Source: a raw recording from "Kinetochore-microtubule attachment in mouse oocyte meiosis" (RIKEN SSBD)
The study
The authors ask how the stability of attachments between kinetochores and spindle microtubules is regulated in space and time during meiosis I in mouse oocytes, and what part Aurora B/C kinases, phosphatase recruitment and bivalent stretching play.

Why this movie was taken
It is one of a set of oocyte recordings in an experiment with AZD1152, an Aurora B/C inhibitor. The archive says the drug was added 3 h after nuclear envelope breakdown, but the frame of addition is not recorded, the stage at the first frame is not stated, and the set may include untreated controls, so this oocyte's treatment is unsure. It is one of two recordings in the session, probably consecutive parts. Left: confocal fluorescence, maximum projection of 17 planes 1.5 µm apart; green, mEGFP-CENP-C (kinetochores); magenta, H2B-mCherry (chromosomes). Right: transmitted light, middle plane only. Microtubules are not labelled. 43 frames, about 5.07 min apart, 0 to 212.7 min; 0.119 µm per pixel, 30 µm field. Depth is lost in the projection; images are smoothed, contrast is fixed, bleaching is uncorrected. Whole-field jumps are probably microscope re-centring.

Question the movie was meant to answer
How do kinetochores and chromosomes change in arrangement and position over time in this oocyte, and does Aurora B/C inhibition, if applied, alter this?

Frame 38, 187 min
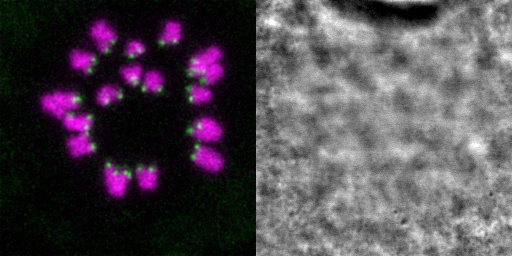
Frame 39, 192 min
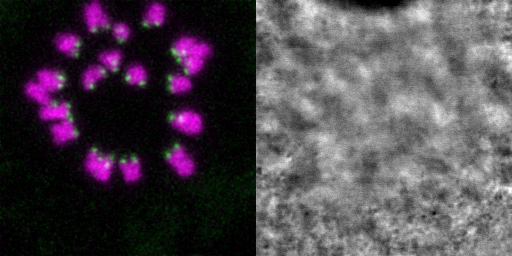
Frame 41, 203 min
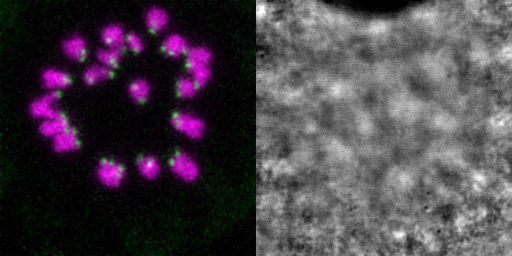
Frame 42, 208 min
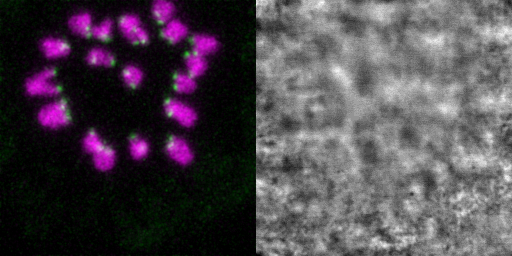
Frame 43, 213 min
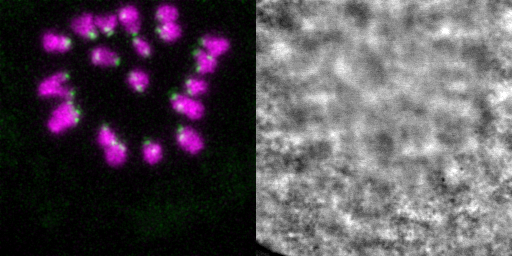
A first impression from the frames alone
Inner bivalents separate their kinetochores within the ring plane, along non-parallel axes, which fits poorly with simple biorientation. Seen: at 213 min the three inner bivalents carry separated CENP-C foci about 1.8-2.4 µm apart in projection. Their focus-to-focus axes fan out, differing by roughly 40 degrees between the left inner bivalent and the one over the core. Established: on a bipolar spindle, bioriented bivalents share one axis, perpendicular to the chromosome belt. Inference: if the ring is the equator seen face-on, bipolar stretch should point along the view and be foreshortened, so this in-plane separation challenges the notes' reading of early bipolar pulling. The microtubule mass may still be apolar or multipolar, so that kinetochores are pulled toward different local foci or across the core. Alternatively, the ring is strongly tilted.

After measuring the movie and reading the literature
Chromosome pairs inside ring lack one axis
In one mouse egg cell, about two hours into its first division, three chromosome pairs inside the chromosome ring have their ends separated along clearly different directions, and by the end of the recording these directions have come closer together, as expected while the spindle is still settling.

On a finished spindle, bivalents are pulled along one shared axis. The first reader saw three bivalents inside the ring pointing different ways and thought this fitted poorly with simple two-sided pulling.

What could not be tested comes first: no depth, microtubules or poles were recorded, and no second oocyte of this stage was available. Everything below is direction in a projection, in one oocyte.

The spread is real for 3 of 3 inner bivalents. At 213 min they have foci 2.46, 1.79 and 1.17 µm apart at 14, 48 and 69°. The left-core difference is 55°, not 40°, and was 71-85° at frames 39-41. Focus error does not account for it, but three axes alone never differ reliably from random at frame 43 (p=0.26).

A test without hand-picking, on isolated bodies with two foci, finds no common direction in 8 of 8 frames from 34 to 41, and one in 2 of 2 frames at 42-43. Seven hand-picked bivalents agree at the end (R=0.80, p=0.007, borderline for eight frames), but they also shared a direction at frames 37-38 and lost it. Between frames 39 and 43, five of seven turned clockwise and two anticlockwise, so they draw together from different sides. Core and bar chromatin moved between their kinetochores, V to rod; the left bivalent's total offset did not change.

Could projection make this? Partly. In-plane separation alone is ordinary: it occurs in all three later movies. A simulated tilt can also produce wide spreads, if axis scatter is generous. But in the later oocytes 0 of 28 usable frames show inner axes 55° or more apart (largest 41°), against 3 of 3 here, even for rings seen nearly along their axis. A fixed, mature spindle seen at a tilt is therefore less likely. Rising ring tilt may still contribute to the late alignment.

Timing fits an unfinished spindle. The nucleus breaks down at 61-66 min, so these frames are 2.1-2.5 h later, before the archived drug addition. Control oocytes become stably bipolar at 3.4 ± 1.3 h, after several attempts from an apolar or multipolar mass (PMC7253481), and bivalents reorient often at 2-6 h (PMC6063951).

So the observation holds with corrected numbers. The interpretation holds in part: at frames 39-41 there was no shared axis, but this is expected at that age and does not contradict bipolar pulling starting by frames 42-43. Whether bivalents are pulled toward local foci is untested. The source paper could not be read. What is new is small: a description of axes spreading and drawing together in one oocyte. The original stacks, and a microtubule label in new recordings, would decide.

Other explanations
1. Local pulling toward several foci, as a distinct multipolar stage at frames 39-41 (the first reader's suggestion). It is a form of the best explanation, and these data cannot separate it from a single axis still wandering. Taken as the specific mechanism: about 30%, inside the 75%. For: inner R 0.18-0.28 at frames 39-40. Against: no pole marker; alignment by frame 43.

2. A fixed bipolar spindle with the spread wholly from projection of a small tilt: about 13%. For: a simulation with 25° tilt and 15° axis scatter gives spreads over 55° in 54% of triplets, but 28% with 10° scatter. Against: 0 of 28 frames of later rings show such a spread, so the assumed scatter is probably too large for an established spindle; individual axes turn 42-74° in 20 min.

3. Microscope or cell rotation: about 5%. Three rim anchors turn 12° or less per step and the opposite way at frames 42-43; two bivalents counter-rotate.

4. Wrong pairing or noise: about 5%. Inner bivalents are isolated two-focus bodies; rim pairing is ambiguous in places, and identities of rim pair 'rimT' across frames are not certain.

5. Aurora B/C inhibition: about 2%. The movie ends about 2.5 h after breakdown, before the archived 3 h addition.

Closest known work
Nearest: PMC7253481 (opened in passages). Same: control oocytes pass through an apolar or multipolar mass with several attempts at bipolarity until 3.4 ± 1.3 h. Differs: it images microtubules, not bivalent axes. What is left as new: a description, in one oocyte, of inner bivalents whose axes spread 55-85° and then draw closer.

PMC12457643 (opened in passages). Same: sphere, belt, then stretching; says, citing Takenouchi 2024, that inner chromosomes stretch earlier. Differs: no early axis spread in the passages read.

PMC6063951 (opened in passages). Same: bivalents said to reorient often at 2-6 h; one marked bivalent followed. Differs: hybrid mice, meiotic drive.

PMC7363986 (opened in passages): context only.

Kitajima 2011 and Takenouchi 2024 are known only through these papers; not opened.

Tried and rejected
- All-focus automated pairing: order rises at frames 42-43, but random legal pairings give the same (0.64, 0.62). Rejected as evidence and replaced by the isolated-body test.
- An apparent wide fan of inner axes in L10 under that pairing (inner R 0.18-0.36, frames 7-11): not upheld in isolated bodies (largest angle 9-25° where measurable, frames 5-11).
- Simulation with 15-20° scatter as a sufficient answer: weakened by the narrower spread in later oocytes.
- 'All bivalents turn together': false, 5 of 7.
- Bulk rotation; duplicated frames; saturation (under 1% of chromatin mask): none explains the spread.
- Matching this oocyte to a later recording: not established.

